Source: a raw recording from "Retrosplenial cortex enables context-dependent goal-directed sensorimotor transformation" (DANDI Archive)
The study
Thirsty head-fixed mice learn to lick for water within 1 s of a 3 ms single-whisker deflection, but only during one of two background noises, which alternate every 20 trials; licking after a 10 ms tone is always rewarded. The authors ask how context changes the flow of cortical activity from sensation to movement.

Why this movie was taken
One of many widefield sessions imaging the left dorsal cortex through the cleared skull in calcium-indicator or calcium-insensitive control mice; it was not chosen for its content. Marker: jRGECO1a (mouse line inferred); brighter means more population calcium, but blood volume also alters brightness (no haemodynamic correction applied here). Single cells are not resolved. One dF/F panel, -4.2% (black) to +7.7% (white), each pixel's 25th percentile subtracted. Anterior right, lateral up, midline along the bottom; the top right corner is outside the brain and can flicker with movement. Approximate positions (x, y %): whisker S1 (36,42), whisker S2 (34,26), tongue/jaw M1 (74,52), whisker M1/M2 (70,81), retrosplenial (43,90). 200 frames, 0.15 s each (15 raw frames averaged), 0-29.85 s. Pink noise, whisker rewarded. Whisker deflections 2.9 and 28.5 s (first licks ~3.2, ~28.8 s, water); no-stimulus trials 9.7 s (lick ~9.9 s, no water) and 17.9 s (no lick response). Other movements are not listed.

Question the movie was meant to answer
Does the cortical signal change around whisker deflections, licks and no-stimulus trials, and if so where and when?

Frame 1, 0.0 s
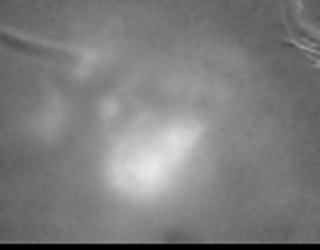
The left dorsal cortex of a thirsty, head-fixed mouse is already active before any listed stimulus, most strongly in a region that is probably limb somatosensory cortex. A broad, elongated jRGECO1a signal lies medial to whisker S1 and extends anterolaterally, as expected for neighbouring hindlimb and forelimb maps, so a paw or postural movement is a plausible but unlisted cause.

A small focus sits at about the whisker S1 site and another just posterior to whisker S2, with a weaker patch in posterior, possibly visual, cortex. With no deflection until 2.9 s, the whisker-area signal could reflect self-generated whisking or spontaneous activity. Most of the rest of cortex, including whisker and tongue/jaw motor areas, is raised by about 1.5–2% without a local peak, so a wider active state probably accompanies the limb signal.

In mice generally, whisker input travels through brainstem and thalamus to contralateral S1 and S2, which excite whisker motor cortex; tongue/jaw M1 is engaged in licking. jRGECO1a sums calcium over many cell bodies and neuropil, and uncorrected blood volume adds to it; the dark band with a bright edge laterally is probably a vessel.

Pink noise makes the whisker rewarded here, so the experiment asks whether a 3 ms deflection spreads from sensory to licking-related cortex, and how that compares with licking without a stimulus.

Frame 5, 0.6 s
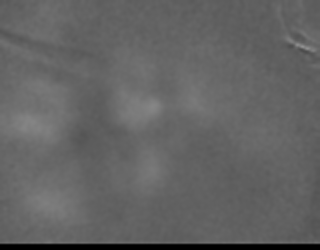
The presumed limb somatosensory population is falling quiet, ending an episode that began before the movie. Its jRGECO1a signal drops by roughly half within the first 0.3 s and leaves only a faint remnant by 0.6 s. It fades largely in place, with no spread into tongue/jaw or whisker motor cortex. The likely cause is that neurons have stopped or sharply reduced their firing, so calcium is being pumped out and unbinding from the sensor. Blood-volume changes usually take a second or more, so a fall this fast favours calcium, although a slower vascular part cannot be excluded. A brief paw or postural movement still fits, but remains unconfirmed.

The rest of cortex also dims, so a wider active state may be ending too. Posterior, probably visual, cortex stays weakly active, and a faint patch lies just anterior to the whisker S1 site at 0.6 s. With no listed stimulus, these small, shifting signals are probably spontaneous activity.

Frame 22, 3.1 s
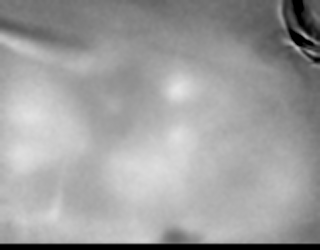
Whisker sensory cortex answers the deflection first, and within about 0.15 s nearly all of dorsal cortex is active as the mouse starts to lick. Before the stimulus, activity is local: posterior, probably visual, cortex rises by 1.4 s, a medial band near retrosplenial cortex by 1.8 s, and presumed limb S1 flares at 2.1–2.3 s and is nearly quiet by 2.7 s, again as a brief paw or postural movement would produce. A weak, probably face S1, focus is already present by 2.9 s.

At 3.0 s separate jRGECO1a foci appear at whisker S1, which rises from about 0.9 to 3.8%, and at whisker S2, from 0.7 to 3.0%. Timing and place fit a stimulus-evoked response; in a related task a whisker deflection evokes the same two foci (PMC8285666). The rest of cortex has already begun a smaller rise, averaging about 1%.

By 3.1 s, around the first lick, this pair no longer stands out, because most of cortex has reached nearly 4%. Limb, posterior and probable mouth S1 now lead; whisker and tongue/jaw motor cortex rise without distinct peaks. Licking, body movement and arousal probably drive much of this second step. Its speed favours calcium over blood volume, although brain motion probably contributes near vessel edges.

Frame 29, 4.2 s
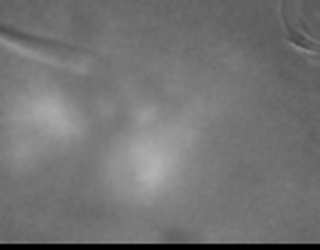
The widespread active state collapses within about a second of the first lick, leaving activity mainly in presumed limb somatosensory and posterior cortex. Until about 3.75 s the probable mouth or face S1 focus stays strong, even as cortex around it begins to dim, which fits touch from tongue, spout and water during licking. Tongue/jaw M1 is raised within the broad signal but forms no distinct peak. Whisker S1 falls from its 3.0 s response to about half by 3.3–3.5 s while its neighbours stay bright, so this later phase is not sustained whisker activity; local inhibition after the stimulus is one possible reason.

Presumed hindlimb S1 flares again at 3.75 s, when mouth S1 is still bright, and is the strongest area by 3.9 s as mouth S1 and most of cortex fade. It spreads slightly toward forelimb cortex at 4.1 s, then drops sharply by 4.2 s. This brief burst resembles the earlier limb events and probably reflects a separate paw or postural adjustment. Movement flicker outside the brain also lessens after 3.6 s, so motion may have added to the earlier brightness.

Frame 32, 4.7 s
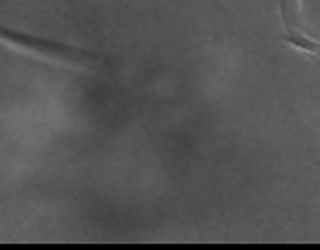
Cortex is settling after the licking response, and areas quiet down at different times. Presumed limb S1 falls first, losing most of its jRGECO1a signal by 4.3 s and fading in place, so the burst that began at about 3.75 s was brief. Posterior, probably visual, cortex remains a distinct focus until 4.5 s and then dims by 4.7 s, which suggests a separate drive rather than one shared decay.

By 4.7 s, tissue around whisker S1 and S2, anterior to limb S1 and near retrosplenial cortex is darker than its surroundings, slightly below the 25th-percentile baseline. Firing may have dropped below its usual level there. However, about 1.8 s after the deflection, increased blood volume could also absorb light and darken active tissue, so this is not clear evidence of inhibition. A faint anterolateral patch remains, but tongue/jaw M1 shows no distinct peak, so any continuing licking is not evident here.

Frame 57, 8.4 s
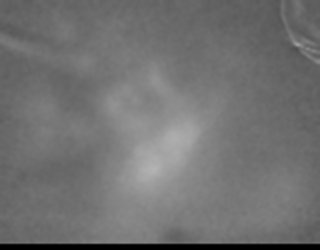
Cortex enters a quieter, self-paced phase in which neighbouring areas swing between low and high activity without a listed stimulus. Retrosplenial and posterior, probably visual, cortex fall together at 5.0 s, to about 3% below baseline. Posterior cortex then rises, falls and rises again in successive frames at 5.3, 5.4 and 5.6 s, before sinking again with presumed limb S1 at 5.9 s. Limb cortex recovers by 6.2 s, while a posterior patch stays dark until 6.8 s and then rebounds brightly by 7.2 s, fading by 7.8 s. Swings this steep are too fast for blood volume alone and do not trace vessel edges, so they probably reflect populations falling silent and firing again together, as in synchronised up and down states. The repeats are close to the limit of 0.15 s frames, so a faster rhythm is possible: in awake mice visual and retrosplenial cortex share bouts near 5 Hz (PMC12894671).

At 6.0–6.3 s a strong focus lights up in probable face S1 and moves toward whisker S1, perhaps with self-generated whisking or facial movement. A sharp spot at whisker S1 and one in forelimb cortex appear at 8.1 s, and by 8.4 s presumed limb S1 flares across both hindlimb and forelimb maps. This repeats the earlier bursts, before the 9.7 s no-stimulus trial.

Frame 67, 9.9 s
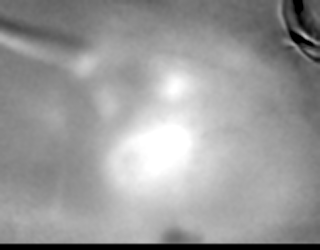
Cortex enters another widespread active state, this time around a self-initiated lick with no whisker deflection to drive it. The limb S1 episode first fades by 9.2 s, and a medial retrosplenial band brightens at 9.3 s. Posterior cortex peaks near 8.9 s and drops below its surroundings by 9.6 s, so these areas are again out of step.

By 9.6 s, a sharp focus just anterolateral to the whisker S1 site strengthens as anterior and medial cortex begin to brighten and movement flicker grows. At 9.75–9.9 s the whisker S1 site itself becomes active, at about 4%, with another spot posterior to S2. Self-generated whisking could explain both, and the timing suggests that arousal or body movement begins before the lick near 9.9 s.

At 9.9 s, presumed limb S1 saturates the display, consistent with vigorous paw or postural movement, and probable mouth S1 forms a second peak. No water was delivered, so water is not required for this mouth response; tongue, jaw or spout contact could drive it. Tongue/jaw and whisker motor cortex rise only within the broad signal. The similarity to 3.1 s supports a large movement-related component there, although motion artefact may add to both. Visual cortex rises less than it did then.

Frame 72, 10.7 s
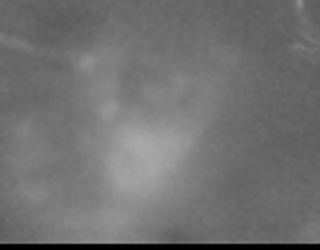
Cortex leaves the active state within about 0.8 s of the unrewarded lick, and its areas shut down in sequence. The probable mouth S1 focus weakens first, by 10.2 s, and is nearly gone by 10.5 s. That fits tongue or spout contact ending after a short, unrewarded lick, although the rewarded trial's mouth signal faded on a broadly similar timescale.

Presumed limb S1 stays saturated until 10.2 s, filling its posterior part as well, then fades in place. Movement flicker has already dropped sharply by then, so motion artefact alone cannot explain this signal. A paw or postural adjustment outlasting the lick is likely, with slow calcium unbinding from jRGECO1a prolonging the decay.

Frontal cortex, including the whisker and tongue/jaw motor areas, falls back without a distinct peak. By 10.7 s it is darker than limb S1 across a sharp oblique border, probably the sensory–motor boundary. Faint foci persist near whisker S1 and posterior to S2, perhaps with residual whisking.

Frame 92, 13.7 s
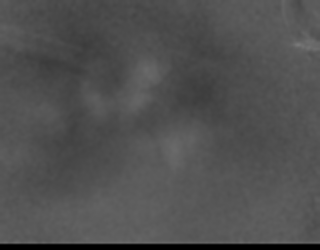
Without a listed stimulus, cortex returns to self-paced activity, and its focus moves from limb S1 to posterior cortex. Limb S1 loses its remaining jRGECO1a signal by 11.1 s, while a posterior-medial band near retrosplenial cortex falls below baseline and a compact focus lights up anterolateral to whisker S1, possibly in face cortex. At 11.4 s this focus widens into an arc while posterior, probably visual, cortex drops into a sharply bounded dark patch. A weaker dark patch lies just anterior to whisker S1 by 11.7 s.

Posterior cortex then rebounds and builds over about a second to 12.6 s. The medial band brightens with it at 12.2 s but has already fallen silent by 12.6 s, so visual and retrosplenial drive is shared only briefly. A focus in probable tongue/jaw S1 appears at 12.5 s and a short streak at whisker S1 at 12.6 s, perhaps from orofacial movement or whisking.

By 13.2 s the posterior signal has collapsed and most of cortex lies near or slightly below baseline. That speed suggests a drop in synchronous firing, although blood volume may deepen the dimming. Forelimb S1 and a ring of neighbouring somatosensory cortex flash at 13.4 s, and only weak somatosensory foci remain at 13.7 s.

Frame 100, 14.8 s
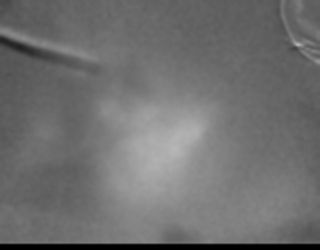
Cortex swings from small, separate activations into a limb-centred active state, this time with no listed stimulus or lick. Forelimb S1 fires a brief burst at 13.8 s that is almost gone by 14.1 s, too fast for blood volume alone. Activity then appears at whisker S1, extending toward S2, and in posterior, probably visual, cortex. Whisker S1 weakens by 14.4 s while the posterior focus strengthens and a faint medial band near retrosplenial cortex appears. Self-generated whisking could engage whisker S1.

A transient lateral patch beside the vessel, perhaps auditory cortex, appears at 14.6–14.7 s as cortex starts to brighten slightly. At 14.8 s limb S1 activates broadly across its presumed hindlimb and forelimb maps, while the posterior focus fades. Frontal cortex rises less, and the average signal is only about a third of that around the licks, so this state is partial. The vessel's paired bright and dark edges sharpen, as does the border outside the brain, so the brain has probably shifted during body movement, which may also distort brightness. Probable mouth S1 forms no distinct peak, unlike around the licks, so a paw or postural movement with arousal fits better.

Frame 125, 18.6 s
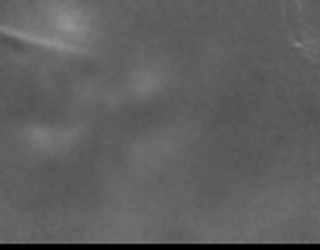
The mouse lets the 17.9 s no-stimulus trial pass without licking, and cortex stays in local, self-paced activity. The limb-centred state ends first: limb S1 has lost nearly all its jRGECO1a signal by 15.5 s. Posterior, probably visual, cortex then swings from a dark patch at 15.3–15.5 s to a bright one at 16.1 s, with a medial band near retrosplenial cortex. It fades by 16.8 s, is bright again at 17.0–17.4 s, dips at 17.7 s as nearly all of cortex returns to baseline, brightens once more at 18.0–18.3 s, and shrinks by 18.6 s. This repeated silence and rebound fits synchronised up and down states, probably in a quieter animal.

At 17.1 s a sharp focus appears in probable face S1, and by 17.4 s a weaker one near whisker S2; both coincide with a patch just lateral to whisker M1/M2. Whisking or facial movement could link them, but this is a guess. At 18.0 s a faint probable mouth S1 focus sits anterior to a darker whisker S1, and from 18.3 s a lateral focus, perhaps auditory, appears. Neither widespread brightening nor strong limb S1 activity follows the trial, unlike at 9.9 s, so the broad state tracks licking and movement rather than trial timing.

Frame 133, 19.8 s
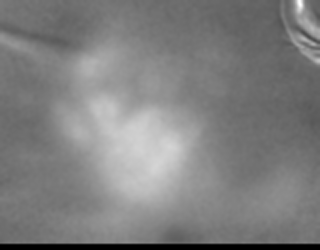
Cortex moves from separate local activations into a third broad active state without a deflection, probably because the mouse starts to move. At 18.8 s probable face S1 and anterior limb S1, likely forelimb, brighten as separate foci; the face focus fades by 19.1 s and the forelimb one only weakens. Posterior, probably visual, cortex falls below baseline at 19.2 s beside a bright patch just anterior to it, again favouring local silencing over a blood-volume change.

At 19.4 s a weak rise spreads across central and anterior cortex while posterior cortex is still dark. Limb S1 then flares within about 0.15 s and stays strong through 19.8 s, with foci just posterior to S2 and at whisker S1, which reaches about 4%, as high as after the deflection. Paw movement with whisking might produce this, so strong whisker S1 activity does not require a stimulus. Much of visual cortex does not join. Mouth S1 forms no clear peak, so licking is a weaker explanation. A faint medial frontal patch could be secondary motor cortex. The vessel's edges reverse at 19.6 s, so brain motion adds some error, but it poorly explains this area-shaped signal.

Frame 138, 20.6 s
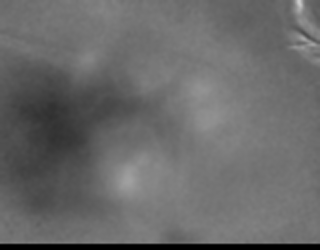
The widespread active state breaks up as posterior, probably visual, cortex fires about 0.5 s after limb S1 and then falls silent. Posterior cortex brightens within one 0.15 s frame at 20.0 s while limb S1 is still strong. Limb S1 then fades in place and is nearly gone by 20.4 s, so the presumed paw movement was brief. The posterior signal dims from its anterior side first, lingering at the far posterior edge.

Between 20.4 and 20.6 s, posterior cortex plunges well below baseline, and the dark zone reaches whisker S1. Blood volume alone is too slow for this, so synchronised silence (a down state) is likely. The step is steep even for jRGECO1a unbinding, however, so an optical contribution is possible, although the vessel edges have flattened and show no clear brain shift.

Meanwhile a focus appears in probable mouth S1 at 20.4 s, perhaps from facial movement or an unlisted lick, and a small hindlimb S1 spot rekindles at 20.6 s.

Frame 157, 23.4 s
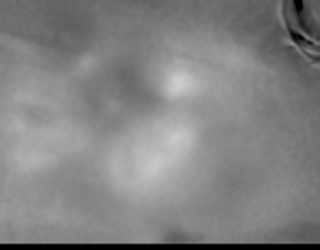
Cortex goes from local silence through another limb burst to a short quiet spell, then into a widespread active state. Posterior, probably visual, cortex recovers for one frame at 20.7 s, is suppressed again from 20.9 s and by 21.3–21.5 s is a deeper, sharply bounded dark zone. Mouth and face S1 meanwhile climb to about 3%, with a small focus in hindlimb S1. The posterior recovery by 21.8 s is too fast for blood volume alone and supports synchronised silence, in successive down states rather than one.

As frontal cortex dims, limb S1 flares at 22.1 s across its hindlimb and forelimb maps and fades by 22.4 s, which again fits a brief paw or postural movement. Posterior cortex stays modestly active until 22.8 s. Only by 22.9–23.1 s does most of cortex settle at or slightly below baseline, through reduced firing, extra blood absorbing light after the burst, or both.

By 23.4 s probable mouth S1 forms a sharp peak and limb S1 and posterior cortex brighten, with flicker outside the brain. This resembles the lick-related states, so an unlisted lick or facial movement with a paw adjustment is likely. Whisker S1 stays comparatively dim, and tongue/jaw M1 has no distinct peak.

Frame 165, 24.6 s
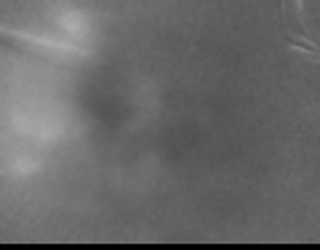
The active state now breaks up in sequence, from mouth to hindlimb to posterior cortex, much as it did after the rewarded lick. Probable mouth S1 peaks at 23.6 s and is gone by 24.0 s, while movement flicker outside the brain subsides by 23.9 s. This supports a brief unlisted lick or facial movement. Limb activity then narrows onto presumed hindlimb S1, peaks at 24.0 s and nearly vanishes by 24.4 s, perhaps as the mouse readjusts its posture.

Posterior, probably visual, cortex surges at 24.0–24.1 s and outlasts hindlimb S1, still weakly active at 24.6 s, so it probably has partly separate drive. The vessel's bright and dark edges sharpen with the surge, so brain shift may add error there, but the signal fills an area rather than tracing edges.

By 24.6 s frontal and somatosensory cortex are dim, from reduced firing, blood absorption or both. A small focus anterior to whisker S1 appears briefly at 24.4 s, and a lateral one, perhaps auditory cortex, persists.

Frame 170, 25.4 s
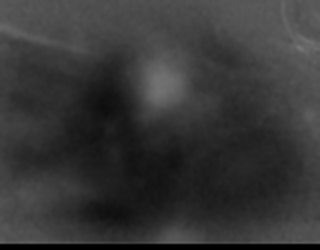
Much of the central dorsal cortex falls into the broadest and one of the deepest silent phases so far, while one small somatosensory population stays active. Before this, two weak foci flicker anterior to whisker S1 at 24.8 s, probably in face or mouth cortex. The lateral, perhaps auditory, focus fades by 24.9 s.

Suppression appears first in posteromedial cortex at 25.1 s, then reaches limb S1 by 25.2 s, and by 25.4 s covers whisker S1 and much of frontal cortex. A remaining patch of probable visual cortex rekindles at 25.2 s but is lost within one 0.15 s frame. This staggered, area-by-area loss is what a spreading down state would produce. Blood absorption after the recent active state may deepen the dimming, but is too slow to explain the final step.

Probable face S1, anterolateral to whisker S1, brightens by 25.2 s and persists, perhaps through local facial input. Its activity, and the milder dimming of lateral cortex and the midline edge, argue against a uniform loss of illumination.

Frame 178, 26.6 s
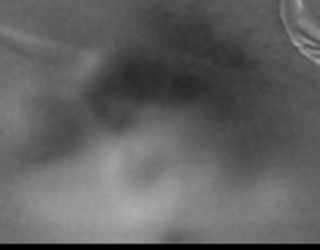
Deep silence comes in two bouts separated by a brief rebound, then gives way to renewed activity that is strongest medially. Posteromedial cortex is darkest at 25.5 s, with frontal cortex also suppressed. At about 25.65 s nearly all of cortex climbs back toward baseline for a single frame, and the probable face S1 focus disappears during that recovery. By 25.8 s visual cortex, whisker S1, limb S1 and face S1 lie at the display floor, with S2 close to it.

Posteromedial cortex rebounds above baseline within about 0.15 s at 25.9 s, while somatosensory cortex stays silent and a second dark patch appears in anterolateral motor cortex. Silence and rebound repeated this way fit successive down states and are too fast for blood volume alone. Some areas fall by about 4% in one frame, which is steep for jRGECO1a, whose signal took about 0.4 s to halve after a visual stimulus (PMC4846379), so an optical contribution remains possible.

The posteromedial patch fades by 26.3 s. Somatosensory cortex is still dark at 26.4 s, then recovers abruptly: by 26.6 s activity spans retrosplenial cortex, limb S1 and medial frontal cortex, with whisker and face S1 still dim. Flicker outside the brain and sharper vessel edges suggest movement is starting, well before the 28.5 s deflection, and may distort brightness.

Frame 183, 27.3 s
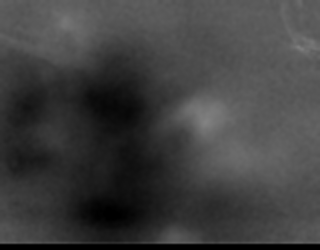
The medial activation proves brief, and silence returns first in retrosplenial and anterior somatosensory cortex, then also takes in posterior cortex. Limb S1 and retrosplenial cortex lose most of their jRGECO1a signal by 26.9 s, when a dark patch forms near retrosplenial cortex and suppression deepens just anterior to whisker S1. Flicker outside the brain also declines, so any movement at 26.6 s was short and did not develop into another widespread active state.

Probable visual cortex instead builds from 27.0 s to a compact focus at 27.2 s, then collapses within one frame. By 27.3 s whisker S1, limb S1, retrosplenial and visual cortex are all suppressed; the somatosensory silence has widened rather than moved away. At the same moment a focus appears in probable tongue/jaw S1, bordering tongue/jaw M1, with weaker activity extending frontally. These opposite changes argue against uniform light loss and fit shifting down states, although so steep a posterior drop may include an optical part. The orofacial focus could reflect jaw or facial movement. The 28.5 s deflection is still to come.

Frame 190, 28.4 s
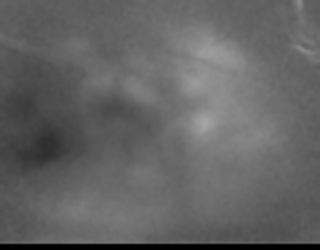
Silence shrinks back into posterior cortex while orofacial cortex becomes active, so the second whisker stimulus will arrive in an uneven network. The broad suppression lifts posteriorly and medially by 27.4 s, with a brief retrosplenial rebound, but lasts longer around whisker and limb S1. Posterior cortex then falls again at 27.6 s. From 27.9 s the deep silence is largely confined to probable visual cortex, sharply bounded at 28.1 s and much weaker by 28.4 s. Such area-sized switching fits successive local down states and is too fast for blood volume alone.

At 28.2–28.4 s anterolateral cortex and probable mouth S1 brighten, with weaker foci near whisker S2 and in probable face S1; tongue/jaw M1 joins only diffusely. Spontaneous jaw or facial movement is likely. Whisker S1 is still relatively dim. Because this rise starts before the 28.5 s deflection, orofacial activity after it cannot all be credited to the whisker stimulus.

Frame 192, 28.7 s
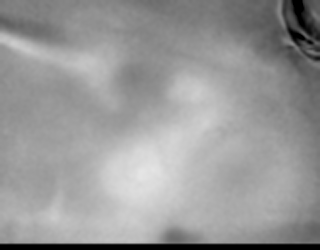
Whisker sensory cortex responds to the deflection first, and within 0.15 s nearly all of dorsal cortex becomes active as the mouse starts to lick. At 28.5 s a compact jRGECO1a focus appears between whisker S2 and S1 and extends toward S1, rising by 1–2% while the average of cortex changes by only about 0.3%. A tongue/jaw S1 focus is also bright but was there before the stimulus. The timing and place of the whisker focus fit a stimulus-evoked response, as at 3.0 s, although the focus lies nearer S2 this time. Whisker cortex also became active without a deflection at 19.5–19.8 s, so self-generated whisking cannot be wholly excluded.

By 28.7 s, just before or around the first lick at about 28.8 s, S1 and S2 peak at about 3.5–4%, but limb S1 is strongest and joins a band reaching probable mouth and face S1. Probable visual cortex also rises out of its silence. This suggests that posture, arousal and lick preparation begin before the spout contact is registered. Tongue/jaw and whisker motor cortex rise only diffusely, so no sensory-to-motor route is resolved. The bright vessel edge and strong flicker outside the brain indicate movement, which probably inflates this abrupt rise; blood volume is too slow to cause it.

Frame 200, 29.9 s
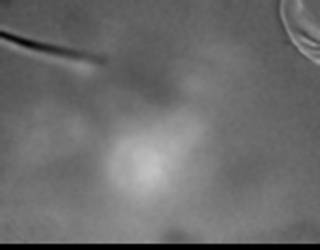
Licking keeps limb and mouth somatosensory cortex active together, while whisker cortex drops out within about 0.3 s of the deflection. Limb S1 is already strong when probable mouth S1 sharpens at 28.8 s, with the first lick. Mouth S1 weakens at 28.9–29.1 s, strengthens again at 29.3 s and is nearly gone by 29.7 s. Tongue, spout and water contact could drive it, but 0.15 s frames cannot resolve individual licks.

Limb S1 climbs again to saturate by 29.1 s, just before the second mouth peak, and its own peak moves toward presumed forelimb cortex by 29.3–29.4 s, perhaps as the paws join in. It then falls back to a fading, probably hindlimb, focus. Cortex just beside whisker S1, toward S2, is darkest at about 29.0–29.1 s, roughly 2% below the cortical average, as after the first deflection; this is early for blood volume and could reflect local inhibition.

Tongue/jaw and whisker motor cortex again lack distinct peaks. Across the movie, the broad state follows licking and probable movement, with or without a deflection, while the whisker-evoked response lasts only one or two frames before that state covers it.

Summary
In mice generally, whisker input reaches contralateral S1 and S2, which excite whisker motor cortex, while tongue/jaw M1 is engaged in licking. Here jRGECO1a reports summed population calcium mixed with blood volume and motion. Dorsal cortex alternated between two regimes. In one, neighbouring areas switched on and off separately, as at 5.0–5.9 and 18.6 s. In the other, most of cortex brightened together and presumed limb S1 was usually strongest. After each deflection a whisker S1/S2 response came first (3.0, 28.5 s), and one frame later the broad state accompanied licking (3.1, 28.7–29.4 s). An unrewarded lick brought it on too (9.9 s). Weaker versions arose with no listed event at 14.8 s (mainly limb), 19.5–20.1 and 23.4 s, probably with movement. Probable mouth S1 peaked around the listed licks. Posterior, probably visual, cortex often followed its own time course. From 25.1 to 26.4 s deep suppression covered much of central cortex, briefly sparing probable face S1 (25.4 s) and interrupted by a one-frame rebound (25.65 s). At 29.9 s activity was again shrinking onto probable hindlimb S1.

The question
Yes for where and when, only partly for why. In the first 0.15 s frame after the deflection, whisker S1 rises from about 0.9 to 3.8% and S2 from 0.7 to 3.0% (3.0 s); at 28.5 s a smaller S1/S2 focus rises while the cortical average barely changes. Both give way within a frame or two to a much larger signal around licking, strongest in limb S1 and probable mouth S1 and diffuse elsewhere, which also occurs at the unrewarded lick (9.9 s). The no-stimulus trial without licking (17.9 s; frames 18.0–18.6 s) shows no such rise, so the broad state goes with licking and movement. Strong whisker S1 activity also occurs without a deflection (9.9, 19.8 s), probably with whisking, so two trials support a sensory response without isolating it. Tongue/jaw and whisker M1 never form distinct peaks. With 0.15 s frames, one context and uncorrected blood and motion signals, neither sensory-to-motor flow nor context effects can be resolved.

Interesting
1. Area-sized silences switch on and off (5.0–5.9, 20.6–21.5, 25.1–28.1 s), often in visual and retrosplenial cortex and sometimes in alternate frames (5.3–5.6 s). They could be down states in a less alert mouse, or an undersampled rhythm like the 5 Hz bouts these two areas share in awake mice (PMC12894671). A calcium-insensitive control mouse shows no comparable steps over visual or limb cortex. Confidence is moderate, because one-frame falls of about 4% are steep for jRGECO1a. The unaveraged frames, with local field potential, pupil and reflectance recordings, would test this.

2. Limb S1 bursts recur (0.0, 2.2, 3.9, 8.4, 22.1 s), and posterior cortex sometimes fires later or outlasts them (20.0, 24.1 s). Paw movements may trigger the bursts, with posterior cortex driven partly separately. Confidence is moderate for the recurrence and low for the cause. Paw video, lagged regression and recording in darkness would help.

3. A zone beside whisker S1, toward S2, is about 2% darker than the cortical average during licking after both deflections (3.3–3.5, 29.0–29.1 s), and again after two deflections in another recording of this mouse. It is nearly absent at the unrewarded lick (9.9–10.2 s), yet present in the unlisted mouth episode (23.4–24.0 s), so it does not require a deflection. Local inhibition could limit whisker input during licking. Confidence is low. Haemodynamic correction, interneuron recordings and many unstimulated licks would separate inhibition from blood absorption.

